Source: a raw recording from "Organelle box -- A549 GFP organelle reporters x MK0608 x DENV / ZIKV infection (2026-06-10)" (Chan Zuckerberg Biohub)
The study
Live A549 human lung adenocarcinoma cells carrying one GFP organelle marker and one mCherry virus reporter are imaged with or without dengue or Zika virus, and with MK-0608, an inhibitor of viral genome replication, or DMSO vehicle.

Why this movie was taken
It is one of 16 fields of the dengue plus MK-0608 (30 µM) condition with this marker; comparison wells are dengue with DMSO, and uninfected with either. It was not chosen for what it shows. Top left: GFP-TOMM20 (mitochondrial outer membrane), maximum projection that may miss part of the cell depth. Top right: label-free phase, one plane. Bottom left: mCherry pAL40, a dengue infection sensor; from general knowledge, not the record, such sensors are anchored in the endoplasmic reticulum and move into the nucleus when cut by the viral protease. Bottom right: merge, GFP green, mCherry magenta. Spinning-disk confocal, 0.352 µm per pixel, gamma 0.7, fixed contrast. Four frames, 0, 6, 12 and 18 h after the first, which came a few hours after virus; virus dose and drug timing are not given. Cells cannot be followed reliably between frames; bleaching, drift and focus are uncorrected.

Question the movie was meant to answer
In dengue-exposed cells given MK-0608, does the sensor's location or the mitochondria's appearance change over 18 h, and in which cells?

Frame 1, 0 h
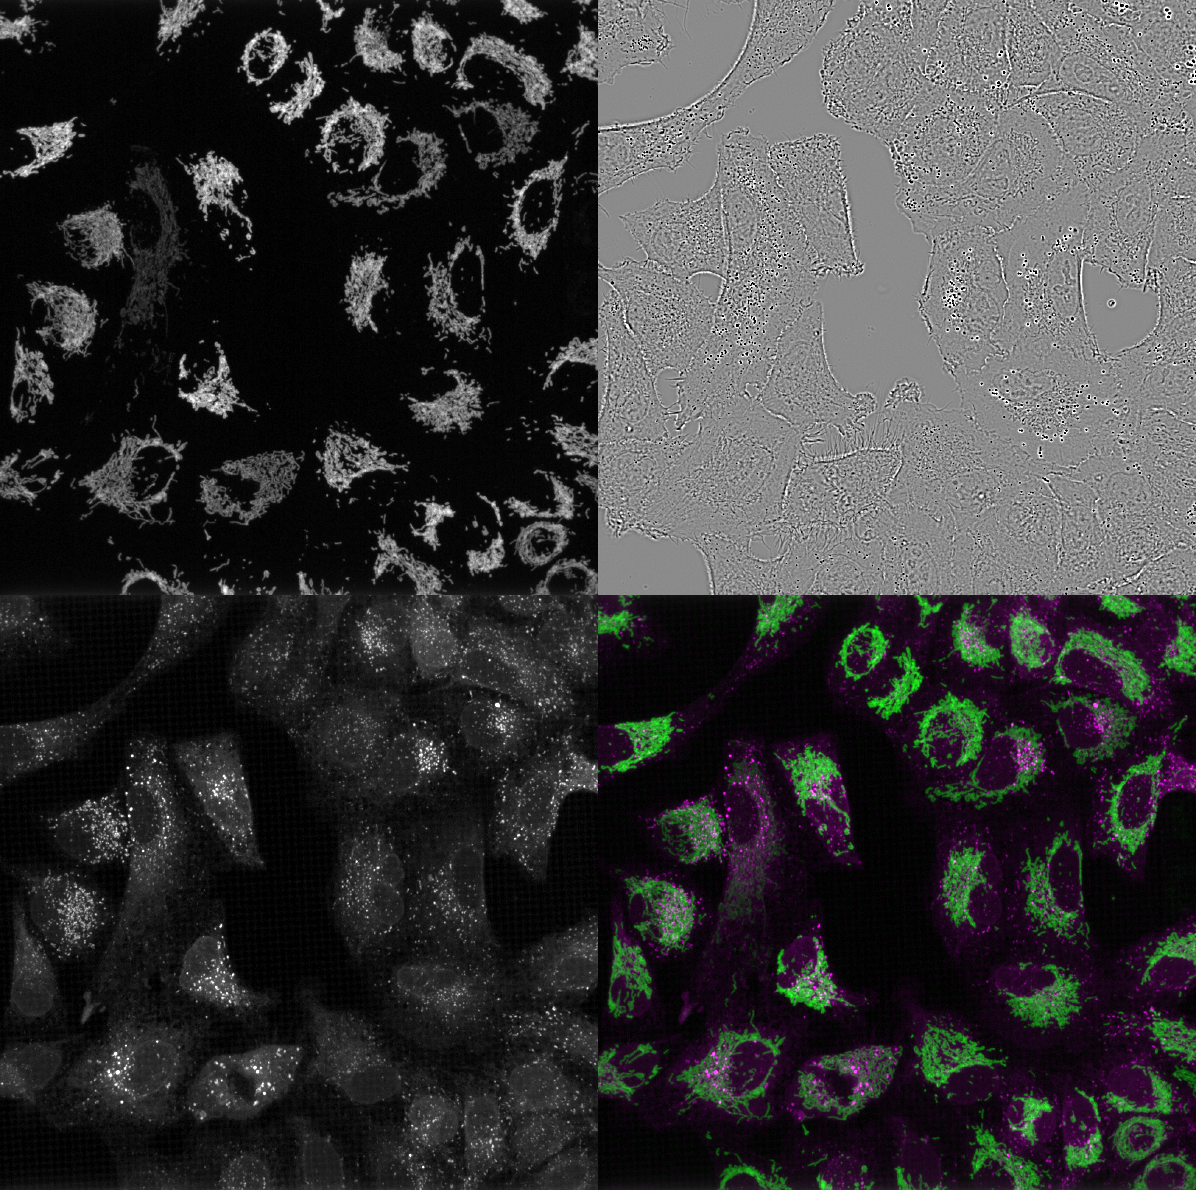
These A549 lung epithelial cells are a host in which dengue must copy its RNA on ER membranes. The incoming genome is translated into a polyprotein that the viral protease NS2B-NS3 helps cut. MK-0608, a nucleoside inhibitor, should stall the viral polymerase, leaving only the little protease made from incoming genomes. The pAL40 sensor, probably ER-anchored until cleaved, would report protease by moving mCherry into nuclei. TOMM20 shows whether mitochondria, which dengue can elongate or otherwise remodel in other studies, keep their form.

A few hours after virus, the cells look healthy: they are spread and attached, forming a patchy sheet with open gaps. Their mitochondria form threads and networks around or to one side of the nucleus, with shorter pieces at the periphery. TOMM20 level varies, and one long cell is very dim, probably reflecting reporter expression.

The sensor is mostly a faint cytoplasmic haze plus bright perinuclear puncta, perhaps lysosomes holding acid-resistant mCherry. Most nuclei are no brighter than their cytoplasm, and one near the lower centre is clearly dark. A few, including that of a compact cell above it, show a smooth, moderate nuclear signal. This early, that could be background leakage or cell thickness as easily as cleavage, so it serves as the baseline. Refractile granules, possibly lipid droplets or vesicles, crowd some cells.

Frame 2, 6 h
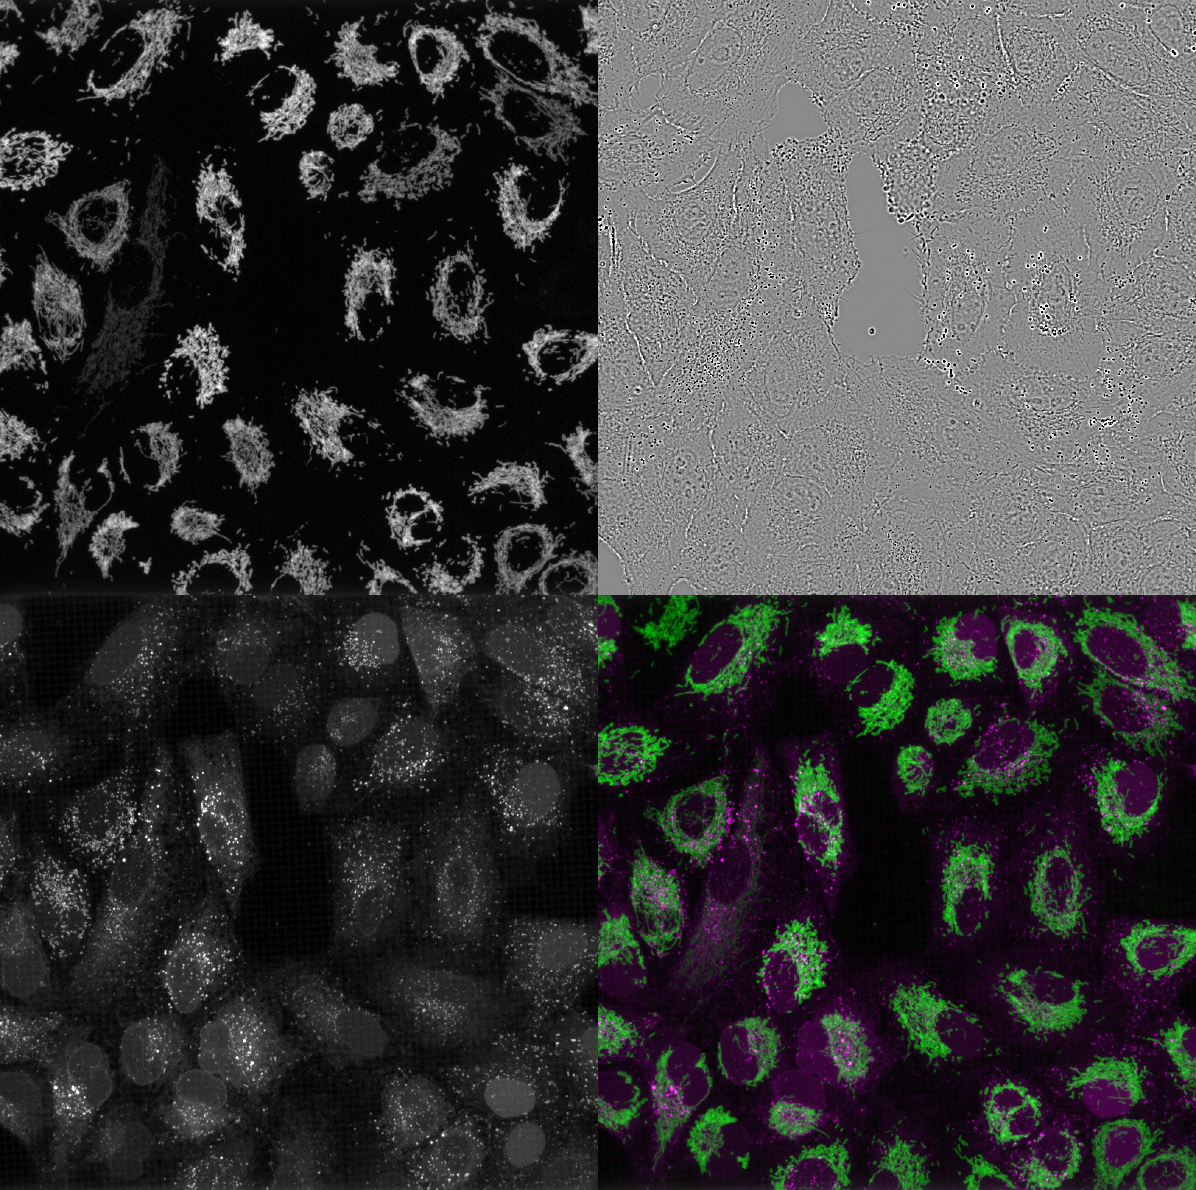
Some cells now hold more mCherry in their nuclei, as expected if dengue protease has begun releasing the sensor. Smooth nuclear signal exceeds the cytoplasm in several cells along the top, lower left and right, most clearly in two neighbouring nuclei at the lower right. Other cells, including the long TOMM20-dim one, keep mainly cytoplasmic haze and puncta. Uninfected fields, with or without MK-0608, show no such smooth bright nuclei at this time, so leakage or cell thickness is an unlikely cause of the clearest ones. A dengue field given DMSO already has many more, so the drug has probably slowed release. The early release seen here could come from protease translated from incoming genomes or from incomplete inhibition.

The cells also stay vigorous: they have spread or moved into most of the open gaps, narrowing the central one. Two small adjacent cells with compact mitochondria near the top are probably recent daughters, though no division was caught. Sensor fills their whole rounded bodies, so they should not be counted as nuclear release.

Mitochondria remain threads and networks, rearranged around nuclei, with no field-wide elongation or fragmentation, including in cells with sensor-bright nuclei. One cell at the lower right holds many small, swollen, ring-like mitochondria, yet its nucleus is not enriched in sensor, so this local change does not follow sensor release.

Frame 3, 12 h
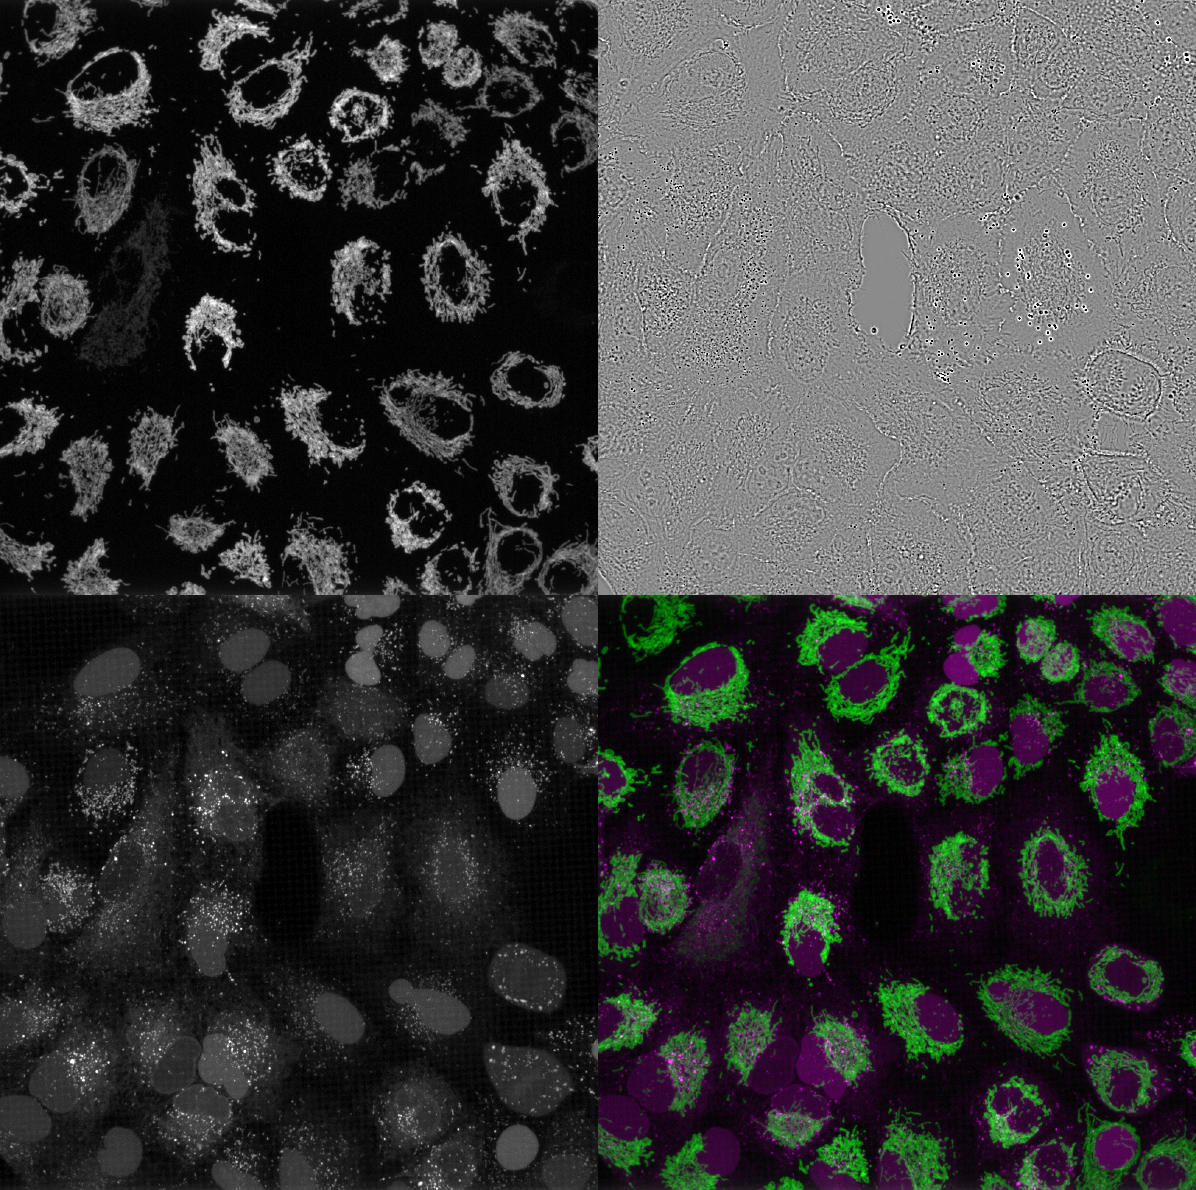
Released sensor now appears to be building up in the nuclei of many more cells. Smooth nuclei stand out from dim cytoplasm along the top, down the right and across the lower half. Uninfected fields, with DMSO or MK-0608, still lack this pattern, so it follows dengue exposure and not leakage or the drug, and viral protease is the likely cause. MK-0608 has therefore not prevented protease activity, though a dengue-DMSO field is further along, with most nuclei bright, which suggests a delay. Because freed mCherry can accumulate, slow cleavage by early protease would also raise the signal without active replication. The long TOMM20-dim cell and two beside the central gap still lack clear nuclear enrichment.

Mitochondria do not change in step with the sensor: a large cell with a bright nucleus keeps long threads, while the two unenriched cells beside the gap contain many short rods.

Two cells at the lower right have pulled in their edges, leaving fine retraction fibres between them. Sensor spreads evenly through each body with no nuclear outline, and mitochondria ring a cleared centre. This fits rounding for mitosis, with the nuclear envelope open and nuclear mCherry mixed into the cytoplasm, better than stress, though chromosomes are not labelled. Elsewhere, the sheet still closes the central gap, and a compact pair at the upper right is probably new daughters.

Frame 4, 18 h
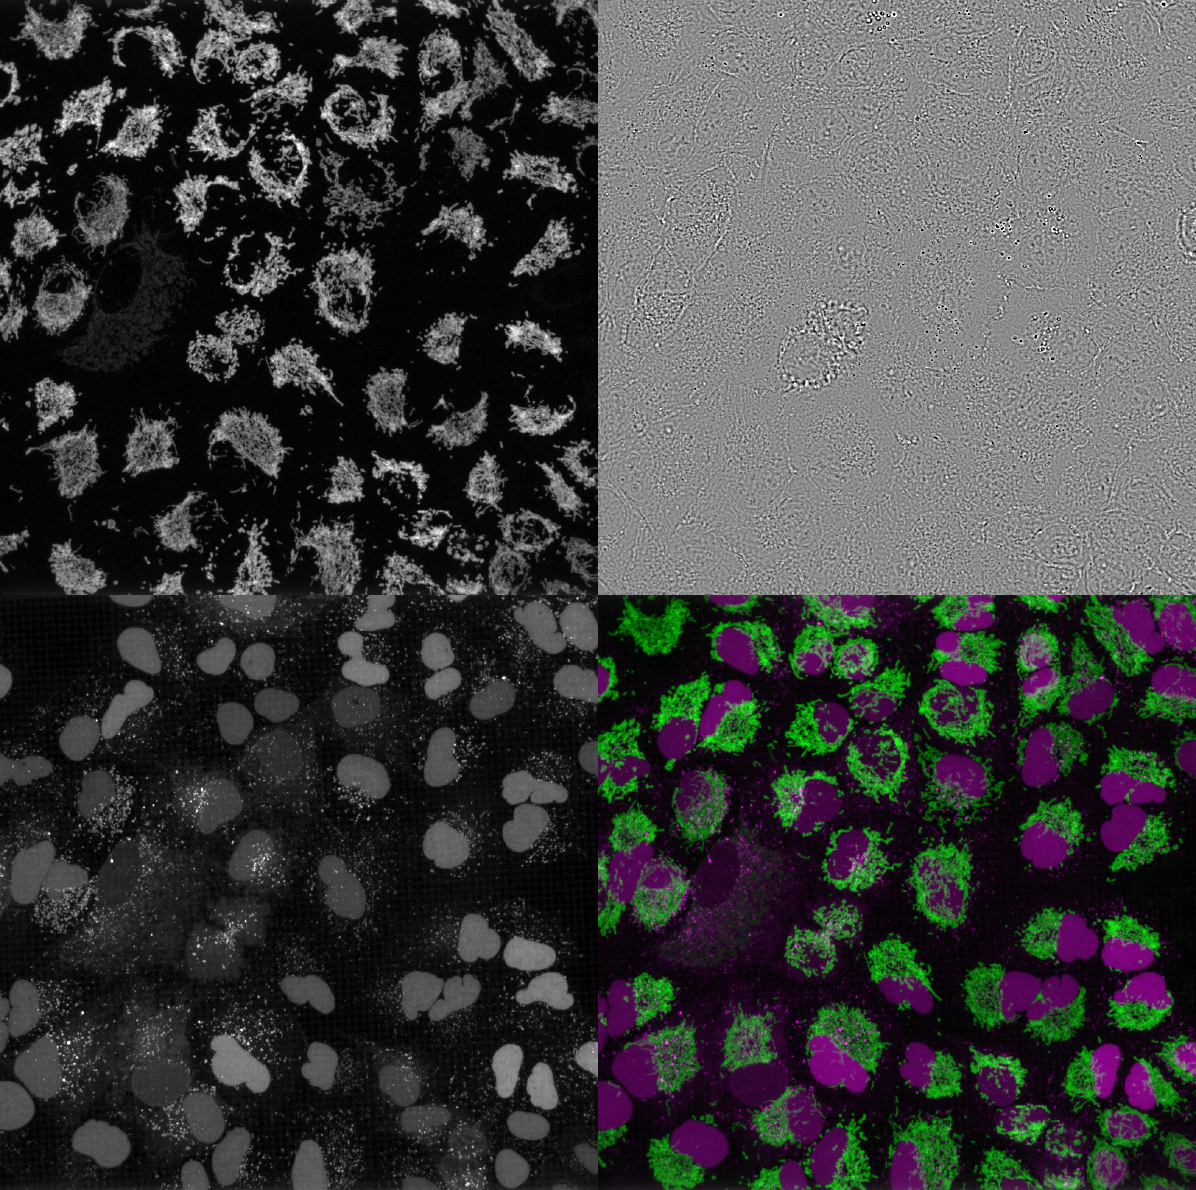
Most cells now hold mCherry concentrated in the nucleus. Smooth nuclei outshine the cytoplasm across the field, brightest at the lower right, consistent with continued sensor release. Uninfected fields, with DMSO or MK-0608, still show almost none, so the shift depends on dengue exposure. This treated field now resembles the dengue-DMSO field about 6 h earlier, which fits slowed but not prevented protease activity. Exceptions persist: the TOMM20-dim cell's nucleus is still no brighter than its cytoplasm, although the contrast between them has shrunk, and several central and lower-right cells remain weak.

Many bright nuclei are notched or kidney-shaped, some with mitochondria gathered against one side. In other work, Zika and West Nile replication vesicles cluster on one side of the nucleus in A549 cells (PMC13288479), so viral membranes could contribute. But uninfected cells also contain lobed nuclei and one-sided mitochondria, so these shapes do not show infection advancing. Filling with mCherry also makes existing notches easier to see.

Mitochondria remain short rods and threads. Fewer form complete rings around nuclei here, but other dengue fields show no consistent shift. A cell at the lower right with weak nuclear sensor contains swollen rings, as one nearby did at 6 h, probably local stress.

The cells still multiply: the central gap has closed and cells are more numerous. In a rough-surfaced central pair, sensor fills both bodies and gathers as puncta where they meet, so they have probably just divided and should not be read as uninfected. The sheet shows no widespread death.

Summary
Dengue's incoming genome is translated at the ER, and the viral protease made there should cut the ER-anchored pAL40 sensor, freeing mCherry to enter nuclei, as with a similar dengue reporter (PMC9640912). MK-0608 should block genome copying and so limit new protease. At 0 h, the sensor was mostly cytoplasmic haze and perinuclear puncta. More nuclei exceeded their cytoplasm at 6 h, many did at 12 h, and most did at 18 h, while cytoplasmic haze fell in many cells. Nuclei clearly brighter than their surroundings (over 2.5-fold, by an automated count that misses some) numbered 2, 7, 19 and 28. A dengue-DMSO field gave 6, 19, 33 and 39, whereas uninfected fields stayed at 5 or fewer with either treatment. The shift therefore depends on dengue exposure and runs roughly 6 h later with the drug. Freed mCherry can accumulate, so rising signal does not prove rising protease or replication. Mitochondria stayed threads, networks and short rods. The sheet closed its gaps and gained cells, probably with divisions under way at 12 and 18 h, without widespread death.

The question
Yes for the sensor, largely no for mitochondrial form. Nuclear enrichment is patchy at 6 h, common at 12 h and present in most cells at 18 h. The long TOMM20-dim cell is the clearest exception; several central and lower-right cells remain weak, and a probable newly divided pair has sensor throughout its bodies. Mitochondria show no field-wide elongation or fragmentation; swollen rings appear in single cells at the lower right at 6 and 18 h, without bright nuclei. Mitochondria beside notched nuclei at 18 h are not specific, because uninfected cells show both features. "Which cells" is answered only partly, because most cannot be followed. The compared fields indicate that dengue exposure drives the sensor and that MK-0608 slows it, but with one or two fields per condition, and virus dose and drug timing unknown, the size of the drug effect is uncertain.

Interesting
1. A TOMM20-dim cell, probably the same one throughout, has no nuclear sensor enrichment at 18 h. It may have escaped infection, translated little genome, or carry a poorly cleaved reporter. Its nucleus has moved from about half its cytoplasm's level to near equality, so slow release is also possible. The dengue-DMSO field keeps a few such cells too. Frequent imaging followed by staining for NS3 and viral RNA would separate these.

2. MK-0608 appears to delay sensor release without stopping it. Protease from incoming genomes, slowly accumulating mCherry, or replication escaping the drug would each do this. With the related Zika virus, RNA production began 10 to 12 h after infection, and this compound kept most of its effect if added by about 10 h (PMC4862633), so timing matters. Confidence is good in the direction of the delay, low in its cause. Viral RNA and NS3 measured at matched hours, with a protease inhibitor added, would test it.

3. Refractile granules, abundant in some cells at 0 h, are sparse by 18 h. If they are lipid droplets, cells may be consuming them, as reported in dengue infection (PMC3185800). But a count of such bright bodies also fell in uninfected MK-0608 cells, and phase contrast weakened here by 18 h, so drug, crowding or focus could explain it. Confidence is low. Neutral-lipid dye in z-stacks, with and without virus and drug, would test this.

